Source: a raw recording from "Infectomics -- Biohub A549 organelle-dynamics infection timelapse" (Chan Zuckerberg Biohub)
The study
Live A549 human lung adenocarcinoma cells carrying fluorescent reporters are filmed over time by combined label-free and light-sheet microscopy, to follow organelle dynamics with and without flavivirus infection. With this marker the collection holds 30 Zika virus fields (MOI 5) and 6 uninfected fields.

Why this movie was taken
It is one uninfected control field (well D6; no virus or vehicle added), for comparison with the Zika wells. Fields of one well can overlap, and nobody chose this one for what it shows. Left panel: fluorescence, green = G3BP1 (cytosolic; gathers in stress granules), magenta = pAL17, a viral infection reporter. From general knowledge, not the record, such sensors are anchored in the endoplasmic reticulum and move into the nucleus when viral protease cuts them. Right panel: label-free phase of the same field, one plane. 55 frames, 30 min apart, from 3 to 30 h after the other wells were infected (the archive's time, taken as the first frame); no clock or scale bar mentioned. 0.227 µm per pixel. Fluorescence is a projection that may miss part of the cells' depth, at fixed contrast, gamma 0.7; bright parts can saturate. Bleaching, drift and focus are uncorrected.

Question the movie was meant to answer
Without virus, how do the distributions of G3BP1 and the reporter, and the cells' shape, number and behaviour, change or stay the same over about 27 h?

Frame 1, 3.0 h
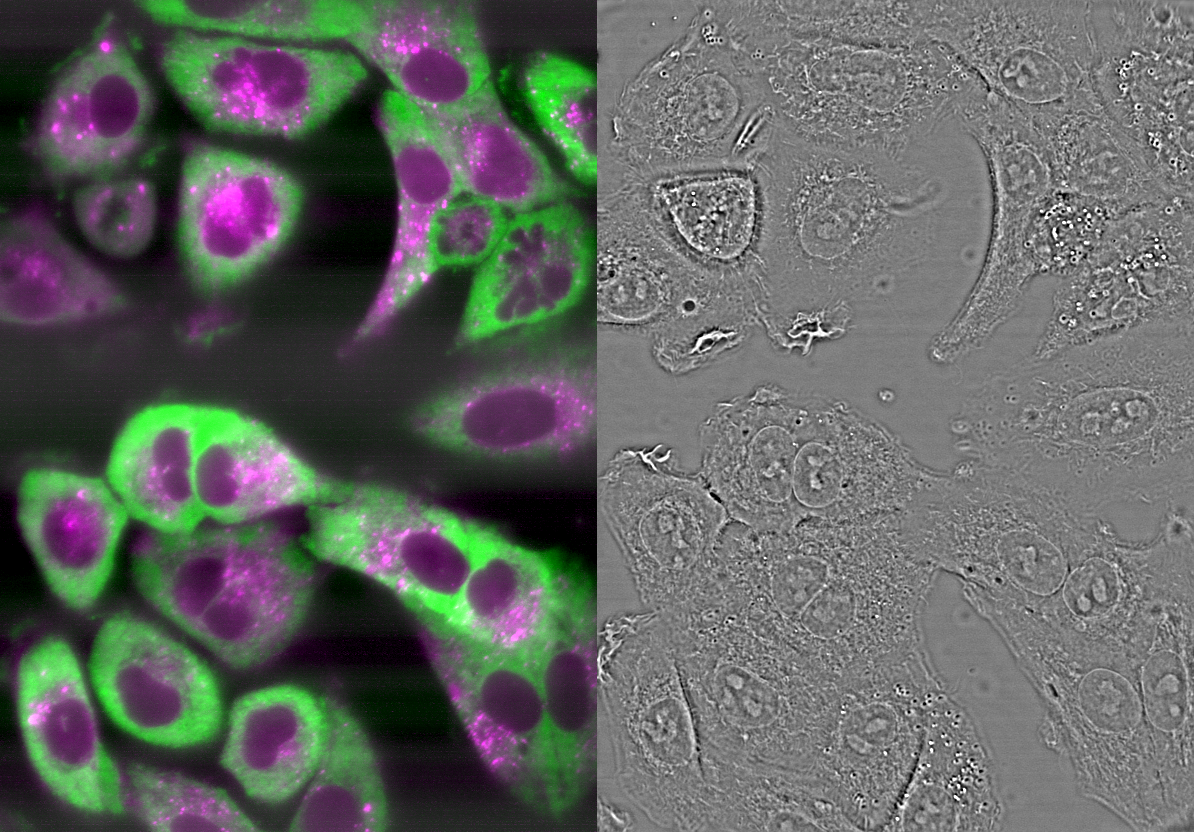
These A549 lung epithelial cancer cells form a patchy, subconfluent layer, and without virus they show the baseline for two sensors. G3BP1 is an RNA-binding protein that normally stays dispersed in the cytosol. When stress stalls translation, it condenses with untranslated mRNA into stress granules. The pAL17 reporter is probably tethered to the ER until a viral protease frees it to enter the nucleus, so here nothing should cleave it. The test is whether both patterns hold through about 27 h of growth, crowding and imaging.

At the start, most cells look unstressed: G3BP1 fills the cytoplasm smoothly, is largely kept out of nuclei, and forms no clear granules, although its level varies widely between cells. The reporter gathers in juxtanuclear patches and puncta, perhaps ER-derived, Golgi or lysosomal deposits. Nuclei also carry a dim reporter signal, which could be uncleaved background or light from cytoplasm above and below, so faint nuclear signal alone cannot mean infection.

Most cells are spread and in interphase, with nucleoli visible by phase, and ruffled edges border the open gaps. A few differ: one small, refractile cell has weak G3BP1 and may be retracting, while two neighbours hold refractile bodies, probably lipid droplets or vacuoles, that appear to indent their G3BP1-filled cytosol.

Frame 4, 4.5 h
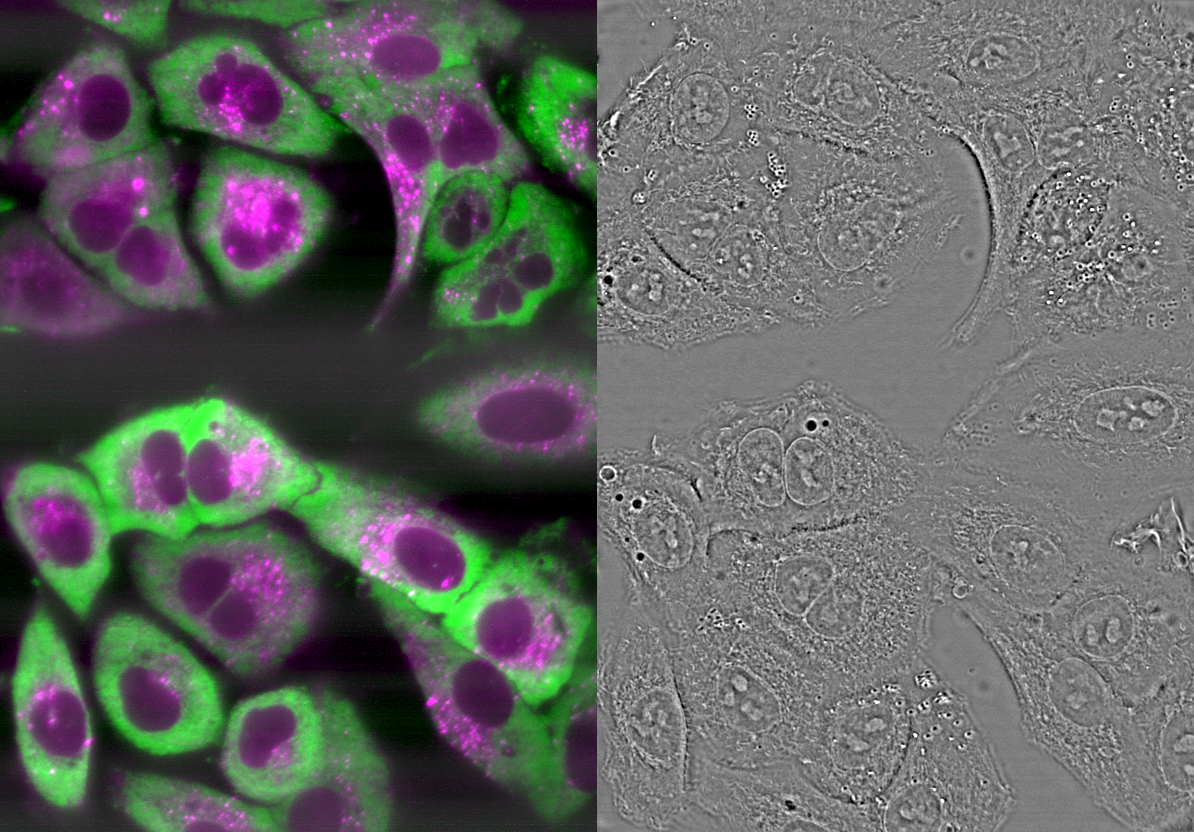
One cell completes division here, so the control population is cycling. The small refractile cell I called possibly retracting was almost certainly in mitosis, its retraction fibres marking the footprint it kept. By 3.5 h two daughters with compact, re-formed nuclei lie in its place, and by 4.5 h they have flattened and spread against their neighbours while their nuclei enlarge, as chromatin decondenses and nuclear import resumes. Their nuclei hold somewhat more reporter signal than many others. That probably reflects mixing when the envelope broke down, or cell depth, rather than cleavage.

G3BP1 remains diffuse throughout, including in the new daughters, so neither division nor imaging has triggered visible stress granules. Reporter puncta rearrange but stay cytoplasmic.

Ruffles appear and vanish at free edges within single intervals. The bright paired cells gain a small G3BP1-excluding vesicle matching a phase-dense body, perhaps a macropinosome. The crescent-shaped cell narrows along the gap, and two adjoining cells further down move their nuclei apart, consistent with ongoing motility.

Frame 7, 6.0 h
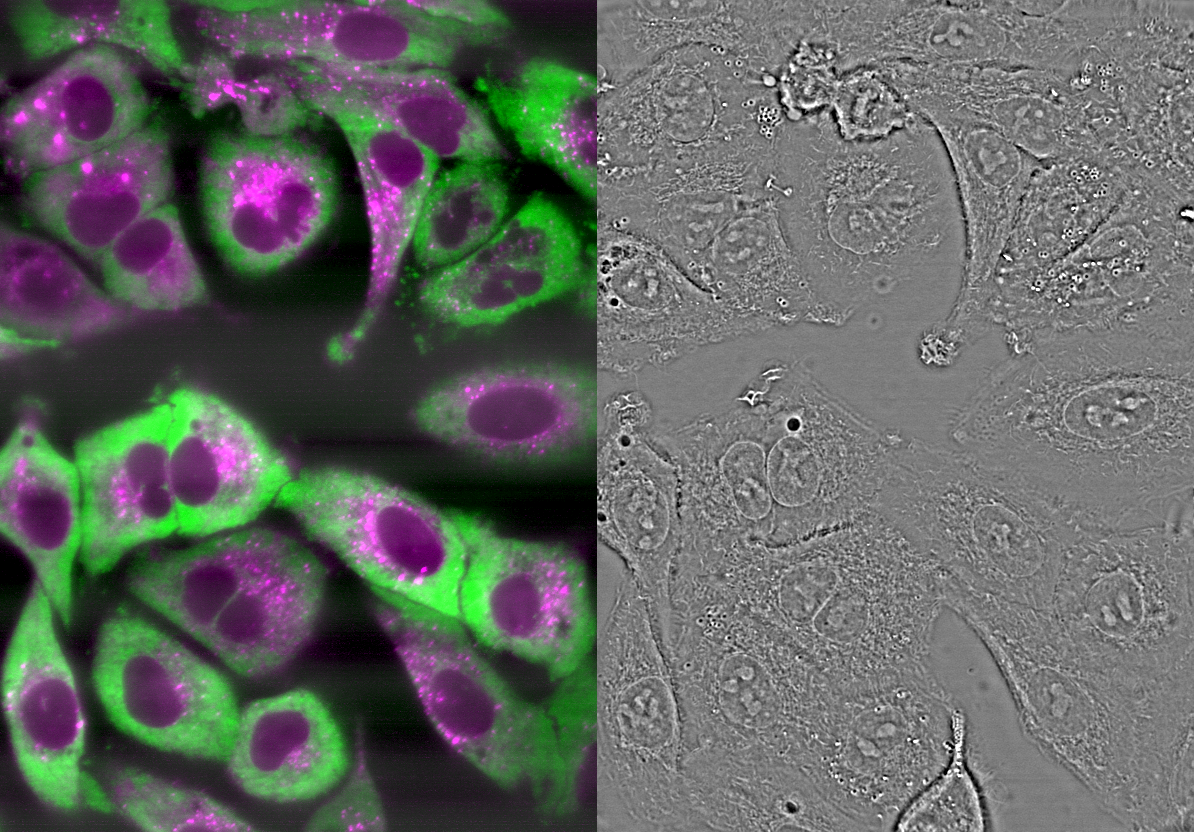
Two more cells round up, probably for mitosis, so the uninfected population keeps cycling. The cell at the upper edge had a lobed interphase nucleus at 4.5 h. Its nuclear outline is lost as it rounds by 5.5 h, and by 6.0 h it has become two blebbing bodies. This timing fits envelope breakdown followed by cytokinesis, when cortical blebs are common, although apoptosis is not excluded until respread daughters appear. Near the lower edge, a cell retracts around a long fibre, resembling the earlier mitotic cell. Both show weak G3BP1, probably partly because rounding lifts cytosol out of the imaged depth.

The crescent-shaped cell broadens and builds a ruffled, G3BP1-containing tip on its tail. The bright pair's vesicle disappears, then another forms beside fresh ruffles, strengthening the macropinosome interpretation. G3BP1 specks beside the vesicle-rich cell lie at its thin margin, so they are more likely protrusions or fragments than stress granules. No nucleus clearly gains reporter.

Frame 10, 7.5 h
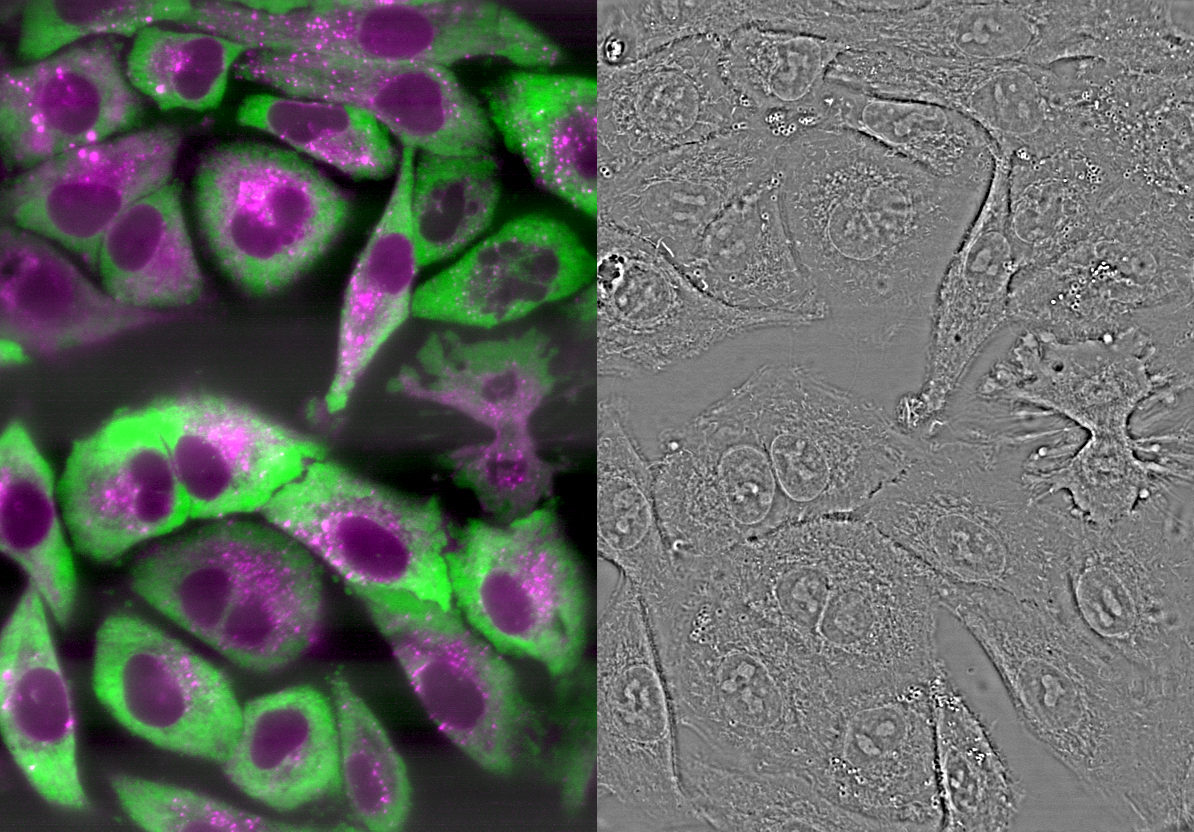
The layer keeps dividing, and one cell goes from interphase to cytokinesis within an hour. The broad cell beside the central gap has an intact nucleus with nucleoli at 6.5 h. By 7.0 h its envelope and nucleoli are gone, and reporter puncta occupy the former nuclear area while the cell is still fairly flat. By 7.5 h a narrow bridge joins two daughters, whose outer edges spread as lamellae while retraction fibres flank the furrow. Reporter inside that area reflects mitotic mixing, not protease cleavage.

The upper-edge pair respread with compact nuclei, confirming division over apoptosis, and their G3BP1 signal recovers as they flatten, supporting the depth explanation. The lower cell also respreads; any sister lies out of view.

The crescent cell's nucleus and body advance toward its ruffled tip while its other end thins, so what I called its tail is its leading end. The marginal G3BP1 specks come and go, favouring protrusions; no stress granules appear.

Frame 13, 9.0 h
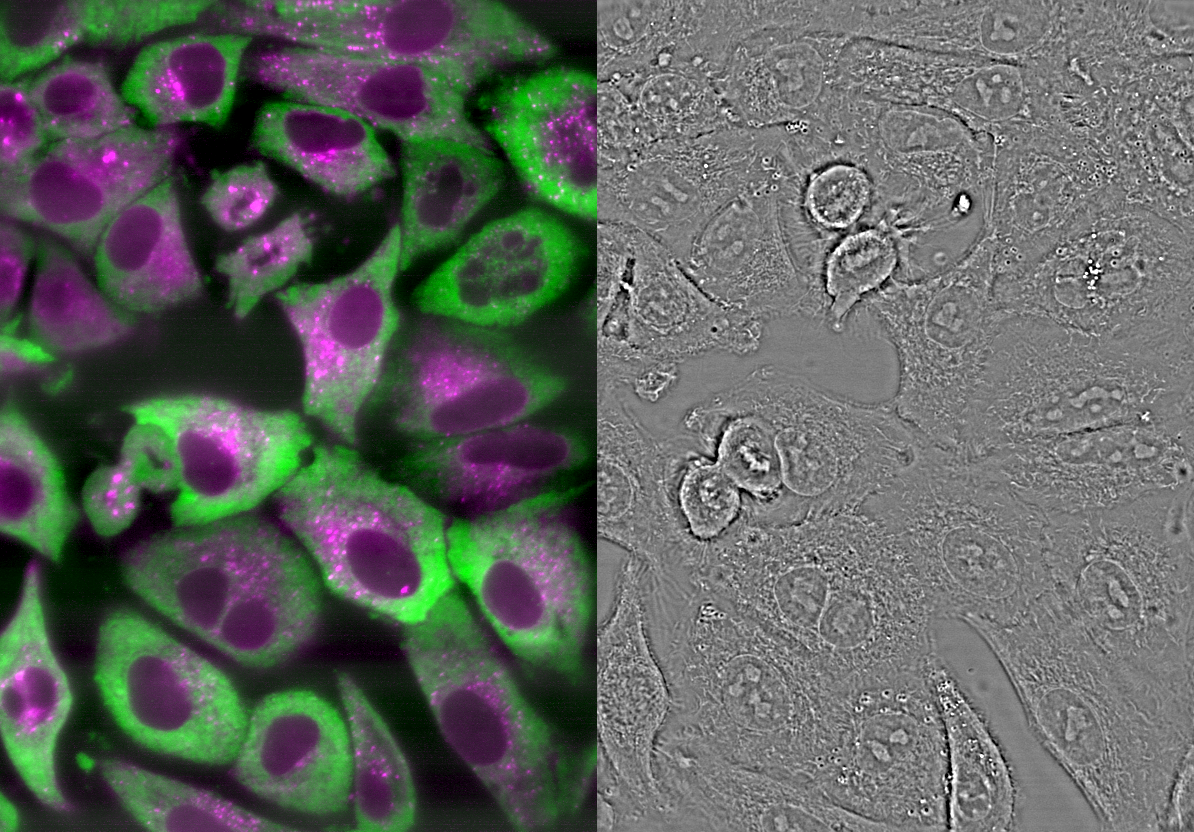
A burst of divisions passes through the control layer, and a reporter mass indenting the nucleus now appears to foreshadow it. In the lobed-nucleus cell above the gap, and in the left partner of the bright pair, the juxtanuclear reporter presses deeper into a nuclear cleft by 8.5 h; by 9.0 h each is two rounded bodies. This is probably membrane gathered at the centrosomes as microtubules and dynein push in the envelope before mitosis, rather than cleaved reporter entering the nucleus. A spindle-shaped cell near the lower left shows the same cleft at 9.0 h, so it may divide next.

Two other cells also round up, and by 9.0 h they leave flattened daughters with re-formed nuclei. The central-gap daughters had already respread by 8.0 h. The crescent cell reaches its neighbour and broadens, filling in the gap.

G3BP1 stays diffuse in most cells, dimming in the rounded ones. Specks in one bright edge cell are probably overlapping reporter puncta, not clear stress granules.

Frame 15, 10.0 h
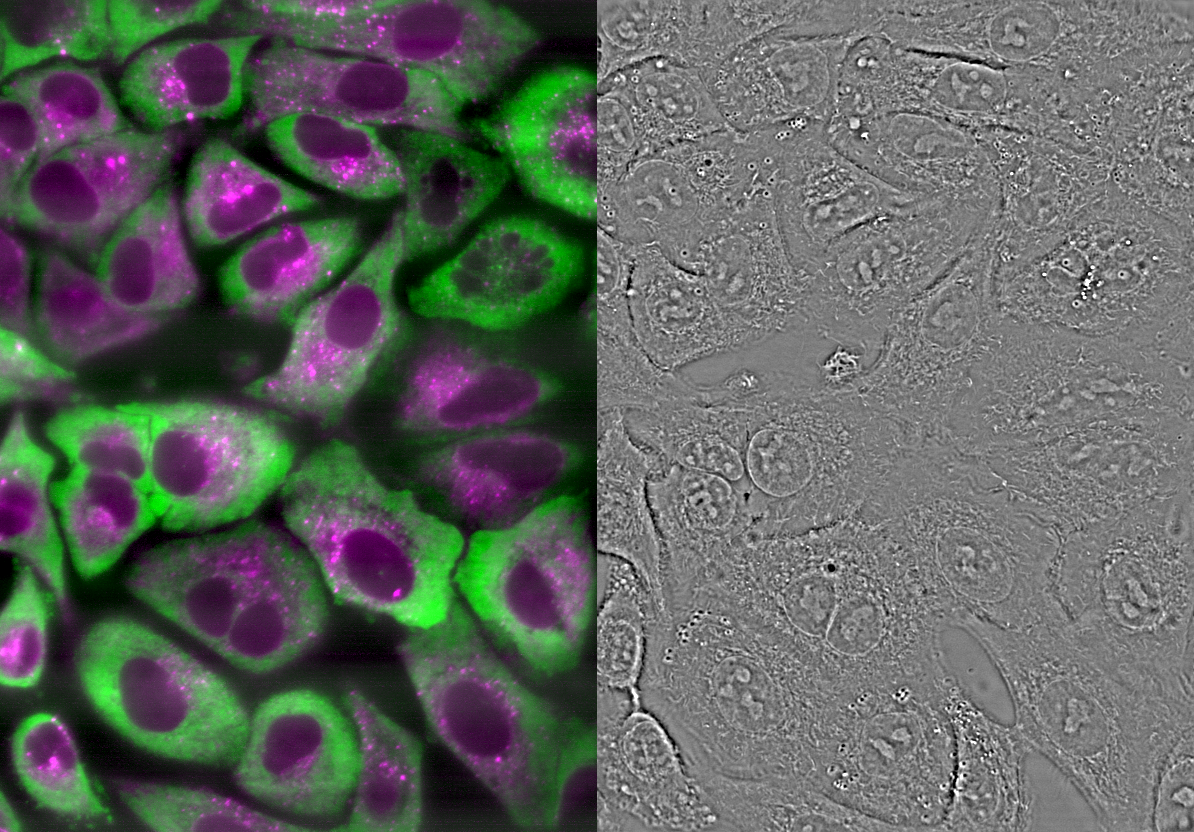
The spindle-shaped cell at the lower left divides, as its reporter-filled nuclear cleft suggested. By 9.5 h it has shortened into a rounded, furrowed cell, and by 10.0 h two daughters are flattening, joined by a thin bridge. This third case strengthens the cleft as a sign of approaching mitosis in these cells, though similar indentations also appear beside new daughter nuclei and so are not specific to it.

Both earlier rounded pairs respread by 9.5 h with re-formed nuclei, and their G3BP1 brightens again. Reporter clusters beside the nuclei, some curved or lobed around it, probably as membrane regathers near the centrosome. The nuclei themselves stay dim, so nothing suggests cleavage.

G3BP1 beads fringe one new daughter at 9.5 h and disappear by 10.0 h as its edge spreads. Their place outside the cell body fits retraction fibres or small protrusions, not stress granules. Spreading cells also narrow the central gap, and neighbours now meet across the lower one.

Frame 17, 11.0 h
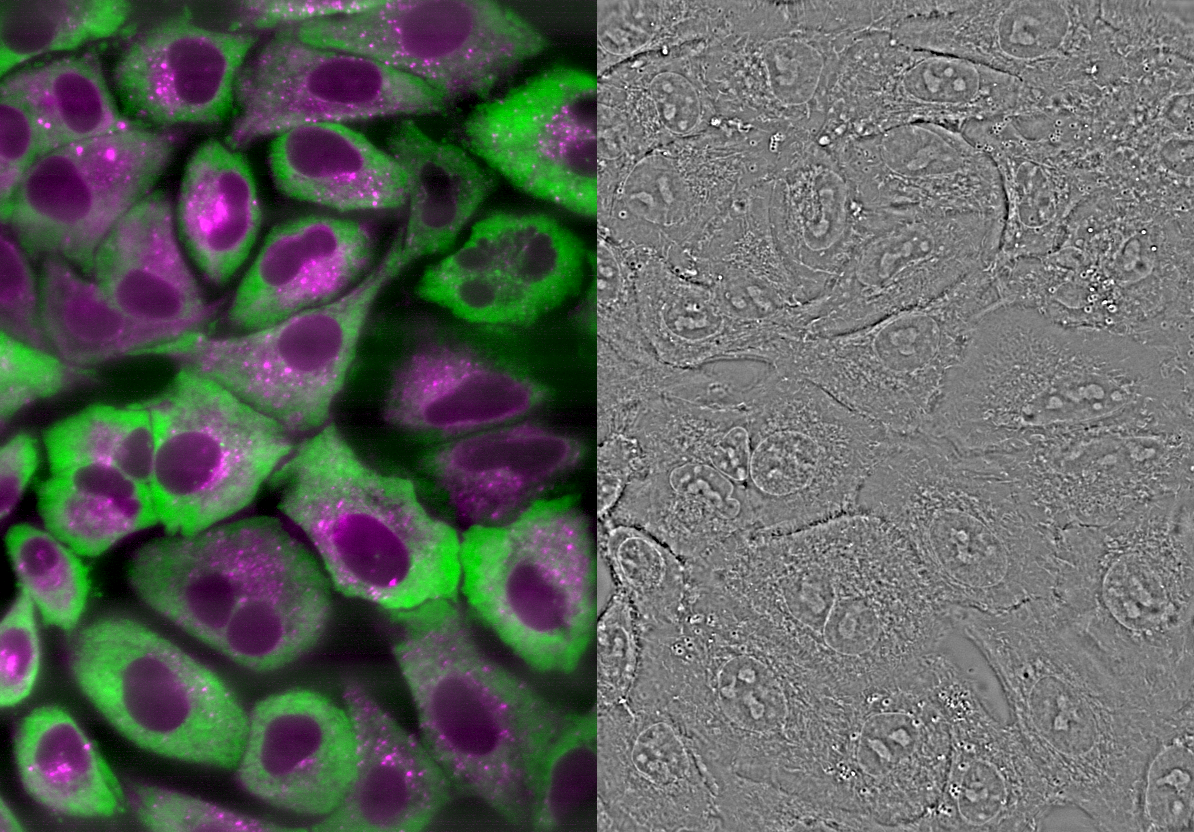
Spreading and migration now nearly close the central gap. The cell on its upper right, with its reporter puncta strung along the advancing side, sends a broad G3BP1-containing protrusion across the free surface by 10.5 h. By 11.0 h it meets the cells opposite, while the right-hand bright cell pushes up from below, leaving only a slit. Open space probably favours lamellar extension, and contact should now restrain it.

Another division probably occurs at the left edge: a spread cell at 10.0 h becomes compact, with weak G3BP1, at 10.5 h, and two smaller bodies occupy the area at 11.0 h. The field edge hides part of this, so a cell moving in remains possible.

In the vesicle-rich cell, a rosette of G3BP1-free compartments resolves into a few larger ones, and phase shows nucleoli in one. Some are therefore probably lobes of a reporter-poor nucleus, not only the vacuoles or droplets I suggested.

The recent daughters keep dim nuclei beside denser reporter clusters. G3BP1 stays diffuse, without clear stress granules.

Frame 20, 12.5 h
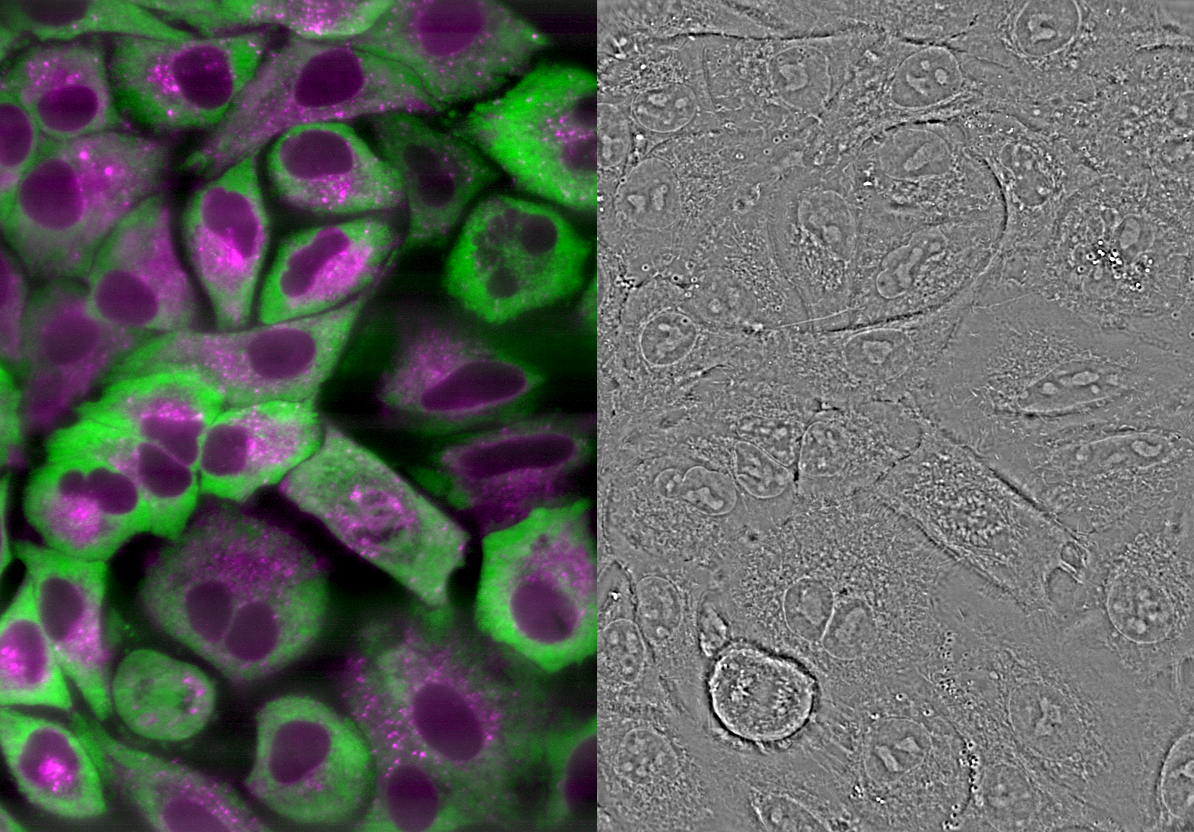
The uninfected layer keeps dividing, and mitosis briefly undoes its gap closure. The bright pair's right partner has a smooth interphase nucleus at 11.0 h. By 11.5 h it rounds up, pulling back from the central slit, with reporter clusters flanking a dark, G3BP1-poor band, probably the chromosome plate with membrane gathered toward the spindle poles. By 12.0 h its two daughters have re-formed nuclei and spread back across the slit.

Two more cells enter mitosis by 12.5 h. The large cell below the slit loses its nuclear outline while still elongated, and reporter mixes into that area; the oval cell at lower left is round, with retraction fibres. Neither these two nor the right partner showed a deep reporter-filled cleft half an hour earlier, so the cleft is not a required forerunner.

The compact left-edge bodies flatten with clear nuclei, supporting division there. The cell with two abutting nuclei, probably binucleate, stays in interphase. G3BP1 remains diffuse, without clear stress granules.

